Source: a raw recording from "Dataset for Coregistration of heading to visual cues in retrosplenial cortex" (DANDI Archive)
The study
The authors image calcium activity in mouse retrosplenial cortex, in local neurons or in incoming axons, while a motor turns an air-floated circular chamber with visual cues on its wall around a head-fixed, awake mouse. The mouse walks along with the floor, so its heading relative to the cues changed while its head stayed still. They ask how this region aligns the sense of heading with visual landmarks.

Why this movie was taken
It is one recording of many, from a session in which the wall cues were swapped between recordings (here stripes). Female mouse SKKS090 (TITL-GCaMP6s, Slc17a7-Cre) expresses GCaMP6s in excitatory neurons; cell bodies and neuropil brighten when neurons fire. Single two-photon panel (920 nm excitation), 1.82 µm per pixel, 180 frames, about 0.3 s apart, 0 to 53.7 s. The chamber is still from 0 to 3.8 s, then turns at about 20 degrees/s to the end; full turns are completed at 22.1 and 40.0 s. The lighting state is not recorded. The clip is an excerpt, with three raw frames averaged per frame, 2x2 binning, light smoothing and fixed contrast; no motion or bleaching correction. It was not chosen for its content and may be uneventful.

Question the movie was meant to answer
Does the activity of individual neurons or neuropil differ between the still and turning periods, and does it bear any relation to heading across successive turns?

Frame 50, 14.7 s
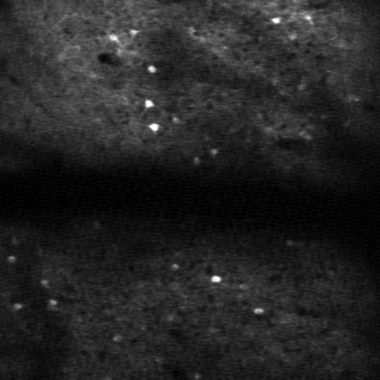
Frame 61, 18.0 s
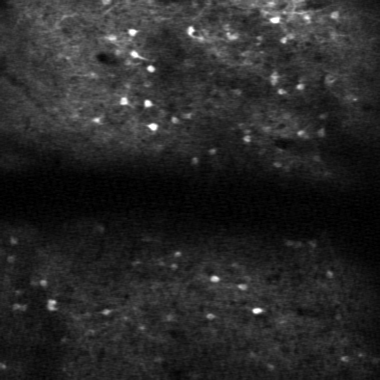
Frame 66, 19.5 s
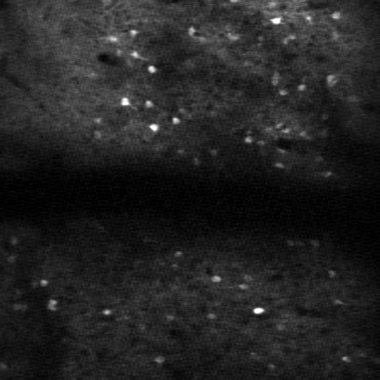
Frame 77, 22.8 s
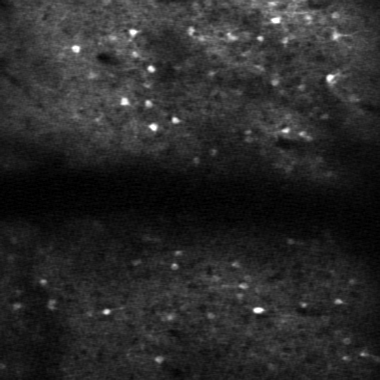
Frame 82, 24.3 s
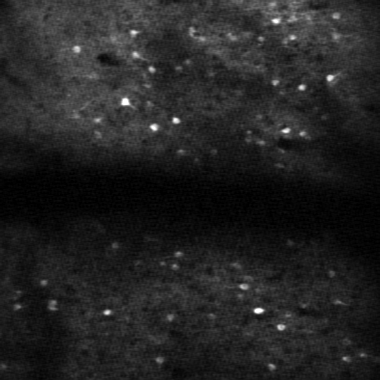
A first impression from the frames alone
Three neurons take over in the same order (A, then B, then C) three times, about every 14-16 s rather than every 18 s turn. Seen in frames: A strengthens by 14.7 s, again by 30.3 s and again by 44.4 s. B becomes strong by about 18.0, 33.9 and 48.9 s, each time as A weakens. C strengthens gradually from about 19.5 s, is intense at 35.7 s, and recovers at about 51 s. Cells of the second phase include a far outer soma in the same hemisphere (18.3, 34.8, 48.9 s) and a soma near the field edge across the midline (18.3, 34.8, 48.9 s). Sparser periods fall near 12, 27-29 and 43-44 s. The repeat interval is shorter than a turn, so the sequence drifts to earlier headings each time. That would explain why C comes early in turn two and why turns two and three match best about 14 s apart. The notes treat these as separate handovers and do not describe an ordered cycle. Known from other work: infraslow arousal fluctuations occur on similar scales, and slow repeating sequences have been reported in medial entorhinal cortex of head-fixed mice. Inference: retrosplenial cortex may be running an internally or behaviourally paced cycle that is not locked to landmarks. Caveats: there are only three cycles, the cells were chosen after viewing, A is also lit weakly from 7.5 s and again near 21 s, C stays lit from 36 to about 46 s, and tissue slides near 18, 34 and 49 s could carry B in and A out of focus.

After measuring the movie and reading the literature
Brain slides, not a clock, time the switch
Two mouse brain cells do light up one after the other three times, and a third joins twice, but the handover falls when the tissue slides sideways by one or two micrometres, so there is no good evidence for an internal 15-second cycle, and focus shifts may cause part of it.

Two tests this reading needs cannot be run: depth was not recorded, and no running, pupil or video comes with the file. That the tissue slides because the mouse moves is therefore inferred, and a focus change is not excluded.

The first reader saw A, B and C light in order three times about 15 s apart and proposed an internal cycle. After registration, A precedes B three times of three, with a lag near 4 s, but C rises only twice and then stays lit. A also has a rise at 20.7 s that does not fit.

Among about 130 active cells, detrended recurrence near 15 s is no stronger than in randomly shifted traces, though the same test finds a turn-length recurrence in another mouse. Some measures favour the cycle: undetrended recurrence is raised, seven of 132 cells have three suitably spaced onsets (p 0.015), and order carries from cycle two to three. But order carries poorly from cycle one, and of 134 cells only A rises in all three A windows and none in all three C windows. In the same field under star cues A and C are nearly silent and there is no cycle.

What lines up is displacement. A fixed rule finds four sideways steps, at 17.7, 33.9, 37.8 and 48.3 s. A falls at four of four, B rises at three of four, and the outer and edge somata rise at all four. The step at 37.8 s comes 4 s after its predecessor, which no 15 s clock predicts. Response patterns agree across steps (r 0.50, p 0.001) and predict the second clip of this field (r 0.54, p 0.003), at other headings and cues.

The counts narrow this. Only 4 to 5 of 127 cells rise at every step and three fall at every step. Most responding cells dim again about as fast as the tissue returns; only 1 of 28, 6 of 40, 0 of 13 and 1 of 14 outlast it by more than 1.5 s. Three testable fields from other mice do not show the same effect. A focal shift alone could give much of this. B is an exception: bright for seconds after lateral return, and dark at another time in nearly the same lateral position, although depth could differ. A's own rises come before the steps and remain unexplained.

Movement modulation in retrosplenial cortex is published, as are false signals from axial motion. Entorhinal sequences are longer and involve nearly all cells. The passages read in the source paper do not report this. Three-frame averaging and binning could not create the intervals, but a 54 s excerpt makes three repeats easy to mistake for a period. The best reading is irregular, displacement-linked switching, part movement-linked activity and part focus, in unknown proportion.

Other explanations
1) Focal shift alone, about 30%. For: outer cell r 0.80, edge 0.77, B 0.71, C 0.66 with dx; most responding cells return with the tissue; the pattern is conserved between clips of one field and specific to one direction, as optics predicts. Against: B and A stay changed after dx returns; two dark spots keep their contrast roughly constant, a weak control.
2) Internally paced 14-16 s cycle, about 6%. For: A-B intervals 3 of 3, excess of cells with three onsets (p 0.015), cycles 2-3 order. Against: detrended recurrence z 0.9, 1 of 134 cells kept in the A phase and 0 in the C phase, an extra step at 37.8 s, absent in the same field under stars.
3) Heading code drifting against the chamber, about 7%. For: A onset heading 26, -4, -75 degrees; B 110, 68, 9; lighting unrecorded. Against: most cells should recur near 15 s, but median per-cell autocorrelation there is about 0.
4) Post-hoc choice among about 130 slow traces, about 7% alone; likely accounts for C.

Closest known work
PMC7438634 (opened in part), nearest: retrosplenial neurons are locomotion-modulated in light and dark, more than V1, stably over weeks. Same: area, excitatory cells, kept between recordings. Differs: running was measured there; here only brain displacement. Left as new: only that the pattern spans two cue sets and several headings in one field, with depth uncontrolled.
PMC7318612 (opened in part): axial motion during locomotion gives false fluorescence changes in two-photon imaging of awake mice. Same: the confound. Differs: synaptic boutons, with a reference volume; it notes that larger structures change less.
PMC10781645 (opened in part): entorhinal sequences, tens of seconds to minutes, nearly all cells, not in parasubiculum or visual cortex. Differs from a few cells at 15 s with no population cycle.
PMC10060160 (opened in part): drift and gain of thalamic head-direction cells; bears on rival 3 only.
PMC5557927, PMC8853659 and PMC10238096: search abstracts only, not opened; movement sequences in retrosplenial cortex, and arousal or movement-state signals in cortex.

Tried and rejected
Drift, duplicate or spliced frames: small residual shifts, no duplicates. Cycle by recurrence, onset triples and held-out order. Turn-locked code in this clip: not raised after detrending at 17.7 s (z -3.5). Neuropil texture as depth gauge: follows activity, not clean, not used. My first displacement events were partly hand-picked; replaced by a fixed rule, which gave the same four events to within 0.3 s. Broader motion events also included 21.0 and 25.8 s; onset excess near them all was 46% against 28% (p 0.026), and significant in 2 of 5 other movies. Persistence beyond the displacement was claimed for the whole set; the count did not support it. rec_16005557 was not matched to this field (different zoom and view).
Processing: averaging three raw frames and 2x2 binning cannot create 15 s intervals or a sideways step, but blurs fast jumps; bright pixels clip (0.02% of all), flattening peaks of A and B; no depth correction exists. The excerpt (54 s of about 755 s) allows only three repeats, so an apparent period is easy to obtain.

